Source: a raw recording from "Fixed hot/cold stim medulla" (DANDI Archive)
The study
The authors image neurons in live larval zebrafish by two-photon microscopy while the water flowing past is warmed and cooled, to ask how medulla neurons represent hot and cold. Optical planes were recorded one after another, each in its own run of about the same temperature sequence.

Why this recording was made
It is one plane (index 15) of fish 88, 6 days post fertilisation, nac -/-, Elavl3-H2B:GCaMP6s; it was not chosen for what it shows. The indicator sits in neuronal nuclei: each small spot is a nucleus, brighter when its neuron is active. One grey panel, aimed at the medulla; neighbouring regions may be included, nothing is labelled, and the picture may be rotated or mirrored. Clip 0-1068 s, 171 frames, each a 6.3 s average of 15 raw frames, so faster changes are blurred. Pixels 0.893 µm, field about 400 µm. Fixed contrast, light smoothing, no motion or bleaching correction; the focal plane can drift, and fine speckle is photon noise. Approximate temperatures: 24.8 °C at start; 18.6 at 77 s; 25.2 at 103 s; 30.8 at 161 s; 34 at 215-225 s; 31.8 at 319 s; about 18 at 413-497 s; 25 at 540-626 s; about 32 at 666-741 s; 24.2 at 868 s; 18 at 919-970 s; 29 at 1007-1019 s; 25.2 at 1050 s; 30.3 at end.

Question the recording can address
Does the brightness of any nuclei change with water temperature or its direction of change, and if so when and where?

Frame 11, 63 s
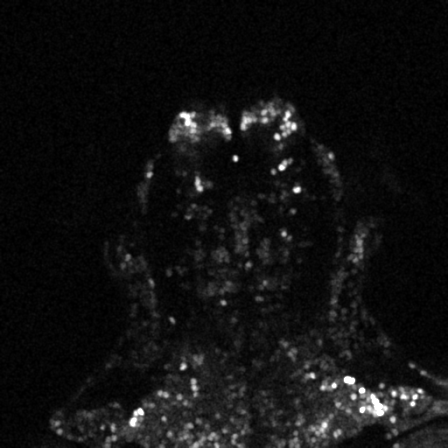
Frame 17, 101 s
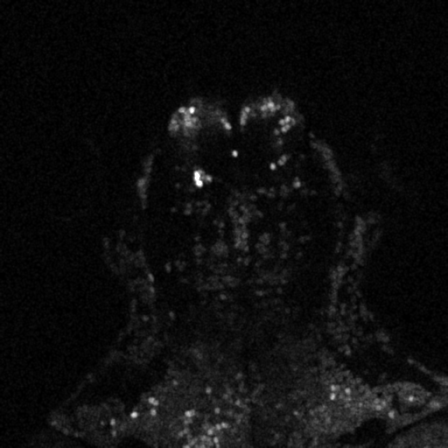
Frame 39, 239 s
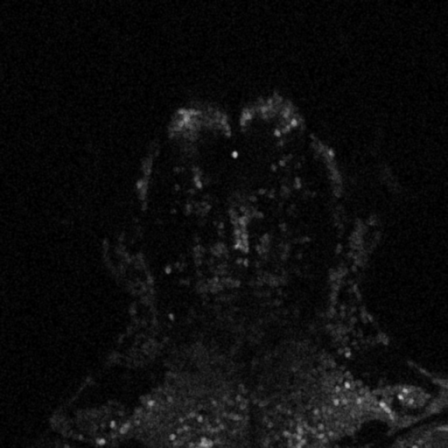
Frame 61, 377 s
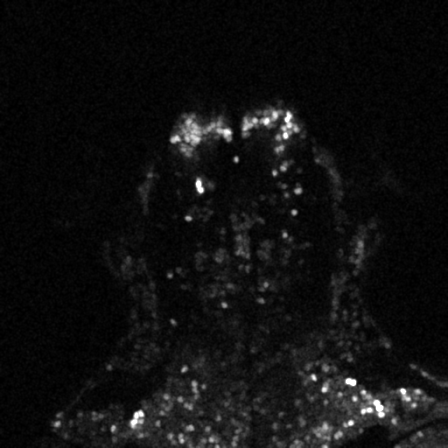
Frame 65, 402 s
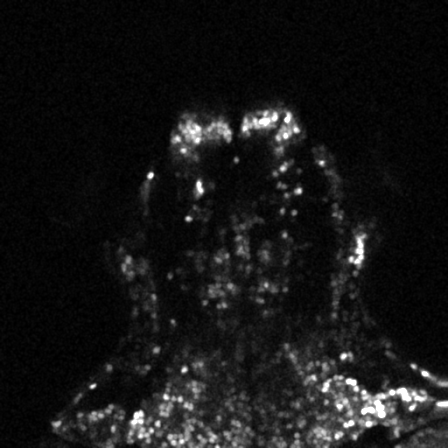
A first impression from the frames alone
Lateral neurons behave like detectors of cooling rate, with a natural stop-restart test in one run. Seen: the same leading nuclei brighten at 38-63 s from about 25 °C, at 352-377 s out of heat near 27 °C, and at 792-798 s. They fade by 842-854 s while the water is almost level near 24-25 °C, and one flares within a single 6.3 s step at 873 s when cooling resumes. Starting temperature and prior heat differ between these episodes but falling temperature is common to all. Inference: they encode falling temperature or adapt fast. The 817-868 s pause separates this from relief from heat better than the ramps alone. Arousal and depth shifts that follow temperature remain possible.

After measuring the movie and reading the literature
Cooling cells pause and restart; mechanism unresolved
In one imaged layer of a larval fish hindbrain, some nerve cells light up as the water cools, mostly dim when cooling nearly stops and light up again when it resumes, but the response builds over tens of seconds and does not follow the momentary cooling speed alone.

What cannot be settled comes first. Tail movement was not recorded, only one plane was imaged, and there is no depth-matched, equally long cooling ramp after cold. The mechanism is therefore untested.

The observation itself is there. The wide, probably rostral tissue holds nuclei on both sides that brighten as the water cools. Of 29 such nuclei that respond near 800 s, 20 fall below half when the water is almost level at 24-25 °C, and when cooling resumes 20 rise and none fall. Tissue structure matches before, in and after the pause (0.82, 0.75), so focus does not explain it. Frame averaging can blur onsets but cannot make a pause this long. The first reader's details need trimming: most cooling nuclei barely respond to the 741 s ramp, leaders are only partly shared between ramps (rank correlation 0.35-0.63), two bright leaders do not fade, and most restart over several steps.

It is not general. Pause and restart appear in another plane of this fish (81 of 140 rise, 11 fall) and in a few cells of fish 72 (13 of 22), but not in plane 2 of this fish (41 rise, 43 fall) or in fish 95 (25 rise, 38 fall); fish 90 had no usable cells.

Do they encode cooling rate? Not momentary rate alone. In the steady 319 s ramp 21 of 145 nuclei respond after 18-31 s and 81 of 145 about 30 s later; at the same 22.3-24 °C only 16 and 20 respond early in the two ramps from 25 °C (with a selection that favours the 319 s ramp). Nor is it cold alone, as the signal drops while 18 °C is held (imperfect depth match in the first hold). A slow sum of recent cooling, adaptation to recent temperature, and cooling below a certain level remain. Adaptation fits group averages slightly better in three of five movies, yet predicts held-out ramps poorly in the main movie (0.07, against 0.50 for level x rate and 0.32 for image displacement).

I first read the silent 1019-1050 s ramp as proof of history dependence. Near 26.5 °C it does draw 2-7% of nuclei against 23-64% in ramps from long warmth, also with local depth match in 52 nuclei of fish 72. But at equal time since cooling began the difference is gone (4 vs 2 of 32; 1 vs 3 of 42), and four of five movies are at another depth then. I keep this as possible only.

The nearest opened paper reports rate-following central neurons in flies. What is left is a modest, real example in zebrafish. No source paper was found.

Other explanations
1. Read-out of momentary cooling rate (first reader's main reading): about 0.1. For: pause and restart. Against: counts above; group silent at 1019-1050 s.
2. Slow integration of cooling rate over about 30-60 s: about 0.3 (inside the broad class). It can explain why short ramps are weak; not excluded.
3. Level-gated rate (below about 29 °C): about 0.3. For: best held-out fit in main. Against: predicts 0.76 at 1045 s, seen 0.08, depth-confounded.
4. Recent-history effect or refractoriness after 18 °C: about 0.2. For: near 26.5 °C, responders by >0.5 are 23-57% (319 s ramp), 28-64% (741 s) and 2-7% (1019 s) in five movies of three fish. With local depth match: fish 72, n=52: 33%, 29%, 4%; main, n=13: 23%, 31%, 0%; plane 6, n=9: 67%, 44%, 0%; a stricter match in main, n=6, gives p=0.06. Against: these windows differ in time since cooling began. At equal elapsed time (18-31 s) with depth matched, 319 s vs 1019 s ramps give 4 vs 2 of 32 (main) and 1 vs 3 of 42 (fish 72): no difference. In fish 72 the 1019 s ramp is also small (28.0 to 25.6 °C).
5. Focal shift: about 0.05 for the pause-restart, but serious at 1019-1050 s (local match to 800 s: 0.48, 0.23, 0.24, 0.10, and 0.72 only in fish 72). Shift follows temperature change (-3.5 to +5.5 px); at the same shift (about -2.2 px) responses are 2.1 at 808 s and 6.1 at 921 s, and the 41 s rise has little shift (-0.2 px).
6. Arousal or tail movement: about 0.1, untestable here.
7. Photon noise: excluded by size and repetition.

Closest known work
PMC10624821 (opened, passages; nearest): Drosophila second-order thermosensory neurons give ON transients that track rate of temperature change whatever its direction or absolute level; their targets need >0.2 °C/s. Same: phasic central thermal responses. Differs: fly, fast steps, heating too. Left as new: only a pause-and-restart example with slow cooling in larval zebrafish hindbrain.
PMC13171105 (opened, passages): mouse cold-selective lamina I neurons; remarks that Trpm8 afferents are likely to have adapted at 25 °C. Differs: spinal cord; no pause test in the passages read.
PMC9831669 (opened, passages): mouse dorsal horn cold circuit, mentions rapidly adapting inputs activated by local cooling. Differs in species and test.
PMC8456632 (opened, passages): zebrafish behaviour at different temperatures; cites heat-perception and heat-circuit papers.
Recalled, not opened: mouse spinal imaging with adapting cold cells, and zebrafish hindbrain heat ON/OFF cells. Leads only.

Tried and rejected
My own first reading, that the silent 1019-1050 s ramp shows history dependence, was weakened by a check and narrowed. Single-nucleus correlation with cooling rate: 1 of 390 above 0.6. Displacement model: held-out R2 0.32, 0.27, 0.13, -0.18, -0.79, so it beats rate and level in main. Low-variance mask for depth was blurred by activity; local patches without active nuclei used instead. Averaging: 6.3 s frames blur fast onsets and could merge a step with a 3-5 step rise, but cannot create a 25-50 s pause and restart; single-plane sampling can hide or reveal nuclei when depth changes; the display cap flattens tops.

